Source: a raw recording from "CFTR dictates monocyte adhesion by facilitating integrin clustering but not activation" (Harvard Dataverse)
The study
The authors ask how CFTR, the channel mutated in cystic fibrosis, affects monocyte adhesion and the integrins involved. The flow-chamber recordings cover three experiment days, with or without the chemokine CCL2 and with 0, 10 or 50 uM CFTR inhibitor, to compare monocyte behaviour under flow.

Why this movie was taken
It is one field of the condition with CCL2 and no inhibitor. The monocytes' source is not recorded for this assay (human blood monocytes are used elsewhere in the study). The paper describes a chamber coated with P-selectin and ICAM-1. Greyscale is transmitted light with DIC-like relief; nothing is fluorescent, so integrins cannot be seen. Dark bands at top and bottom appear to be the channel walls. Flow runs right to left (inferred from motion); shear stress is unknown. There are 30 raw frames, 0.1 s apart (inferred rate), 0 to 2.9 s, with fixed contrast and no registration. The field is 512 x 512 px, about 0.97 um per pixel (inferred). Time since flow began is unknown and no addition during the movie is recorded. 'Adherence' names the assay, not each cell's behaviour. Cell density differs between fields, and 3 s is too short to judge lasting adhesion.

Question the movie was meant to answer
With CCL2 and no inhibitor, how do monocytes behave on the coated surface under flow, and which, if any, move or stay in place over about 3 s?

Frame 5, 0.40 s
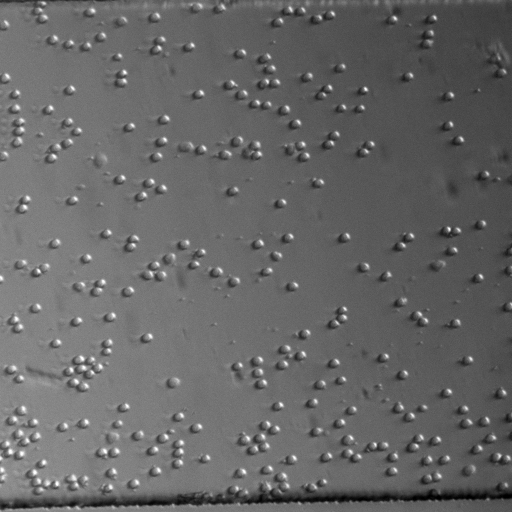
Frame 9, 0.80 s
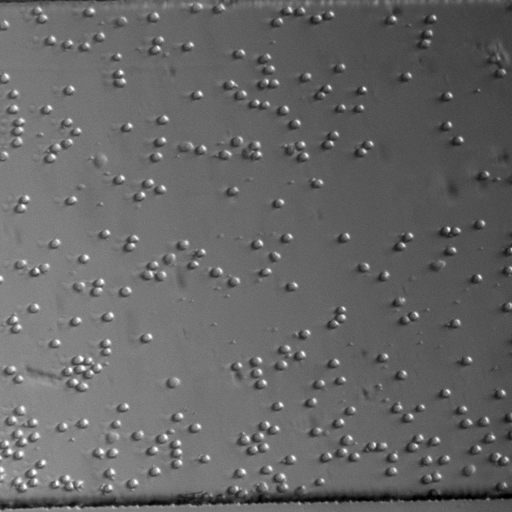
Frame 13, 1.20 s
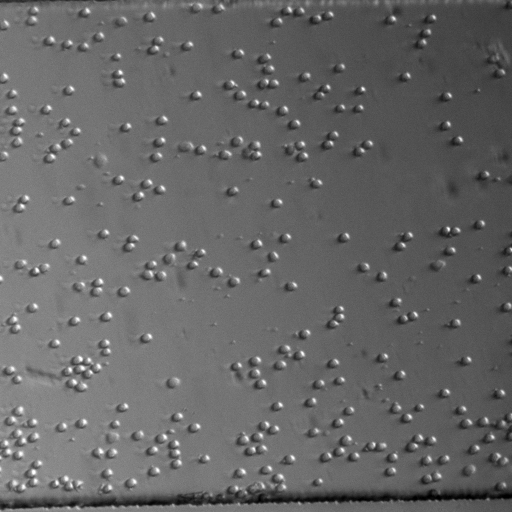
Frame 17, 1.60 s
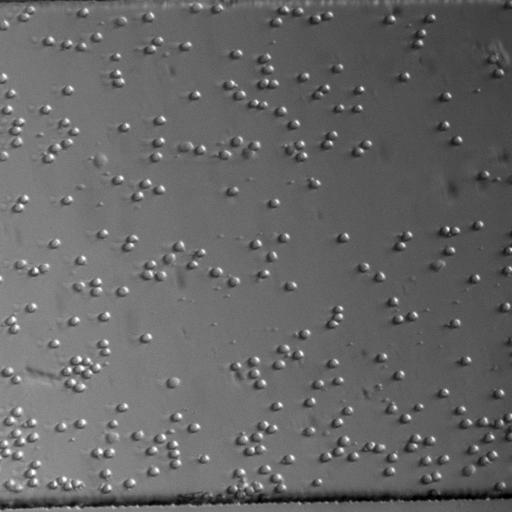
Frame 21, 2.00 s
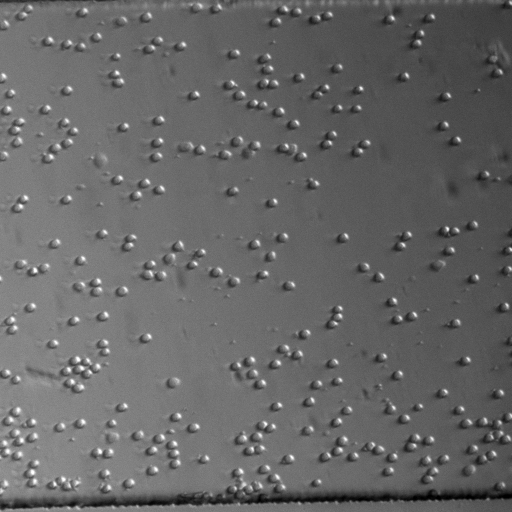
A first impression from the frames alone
Repeated pass-and-stop: cells slip around a neighbour and brake just downstream of it. Seen: several cells hesitate on the upstream side of a neighbour, soften in focus, jump roughly 10 to 20 µm and reappear close to it on the downstream side or flank. In the earlier cases they then slow sharply, while the last one ends the movie against another cell. Established: flow slows in the wake of an attached cell, and leukocytes can bind each other. Inference: the bound cell may act first as a bond-stripping obstacle and then as a lee trap, so dense carpets would move by neighbour-to-neighbour hops. The trigger and the brake are unresolved, and easily noticed pairs may bias the impression.

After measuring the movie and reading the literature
Some flowing monocytes swing around neighbours, then slow
In one three-second movie a few monocytes touching a neighbour swing around it in 0.1-0.3 s and slow again beside or behind it, but where they stop is no more often the sheltered side than cell geometry alone predicts.

Most monocytes in this field roll slowly and steadily from right to left. A few do something more abrupt. A cell in contact with a slower neighbour turns round it, blurs, and reappears beside or behind it one to three frames later, where it slows. I confirm this for three of the named events; the fourth ends on the neighbour's flank. The images are single raw frames with a small smooth drift and no splices, so averaging or projection cannot have made it. At 10 frames per second the fastest part is undersampled.

What is not established is the cause. The tests that would decide it, inert obstacles, adhesion blockade and faster imaging, cannot be run here. The one that could be run went against the idea of a lee trap. When each longer hop is compared with cells that began in the same contact state and were moved by the same displacement, 7 of 21 ended in lee contact against 4.9 expected (p=0.15), and 4 of 17 against 2.6 in the five other movies. An earlier comparison that looked significant used an unmatched null, and I withdraw it. A cell that starts in front of its neighbour and moves two radii ends behind it without any trap.

The evidence that neighbours trigger release is also limited. Hops were 2.6 times as frequent in contact as in isolation across six movies (18 versus 8, p=0.03), but neither the main movie (6 versus 2, p=0.16) nor the others (12 versus 6, p=0.10) show it alone. Isolated cells let go and re-brake as well, over 6-11 px, and some cells touching a neighbour are swept away.

Two things keep a real interaction open. In both finely tracked complete passes the cell stayed in contact behind its neighbour for 0.5-0.6 s and then came free in one step of about 3 px. And in two other fields a released cell flew about 70-85 px and stopped touching the lee of a bound cell. Random free spots would give that 21% and 13% of the time, and these cases were chosen after being seen.

My reading is ordinary stop-and-go rolling steered by contact geometry, about 60% likely, with a wake or cell-cell hold at about 30%. Downstream-side capture by an adherent leukocyte is already in print for tumour cells on neutrophils (PMC3281875). The dataset record does not mention the behaviour and the source paper could not be opened. What remains is a description of monocytes pivoting round one another, in a handful of cells, with nothing tied to CFTR or CCL2.

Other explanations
1. Lee trap by wake and/or transient cell-cell bond, about 30%. For: E1/E2 dwell, two far stops, published precedent. Against: no lee enrichment over 21 hops, nor in the other five movies (17), nor in hops without prior lee contact (4/18 versus 4.5). In one of the threshold/radius sub-tests (front-contact starts, 4/5) p=0.005; it is one of about 40 and fails at nearby settings (0.08 and 0.53). Bond versus wake cannot be separated.
2. Neighbour strips bonds and triggers release, about 25% (can coexist). For: pooled hop rate 2.6x. Against: not significant in the main movie or in the other five separately; contact cells also turn slowly for 0.5 s or more (E2, E4); no-CCL2 field 5 runs the other way on tiny numbers.
3. Steric contact or substrate patchiness making clusters where cells both stop and slip. Not tested.
4. Drift, frame splicing, identity swap. Rejected for E1 and E2, which are followed frame by frame with no other candidate cell; possible for some automated hops in crowded wall zones.

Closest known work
PMC3281875 (opened): states that moving tumour cells tend to be captured by an adherent neutrophil on its downstream side, not upstream or lateral, and links it to lower drag and longer contact. Same: stops behind a bound cell. Differs: tumour cell on neutrophil, arriving from flow. Left as new: only a description of monocytes pivoting round one another, with two timed contacts; no new rule.
PMC8230032 (opened): tethers and slings of rolling neutrophils; cites secondary-capture work. Differs: the passages read concern single cells.
PMC13685610 (opened): related study; passages read do not report neighbour passing.
PMC4569560 (opened) and PMC5820395 (opened): no match for the searched terms.
Leukocyte-leukocyte capture through L-selectin/PSGL-1: established knowledge, not verified here.

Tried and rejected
Withdrawn: lee enrichment 7/21 versus 12%, p=0.008, because its null pooled mostly cells that began without contact. A first rerun was faulty: it counted the shuffled cell's own starting place as a neighbour, giving expected values near 15/21; only its rate tests and random-spot figures are used. Corrected in a check over three radii and two thresholds. Matched nulls are sometimes small (n 2-60), and template matching misses broad cells (E3 scored as no contact), so a modest lee bias is not excluded. Several lost tracks were merges or swaps. The 10 uM movie and no-CCL2 field 4 were not opened. The last literature search was refused.

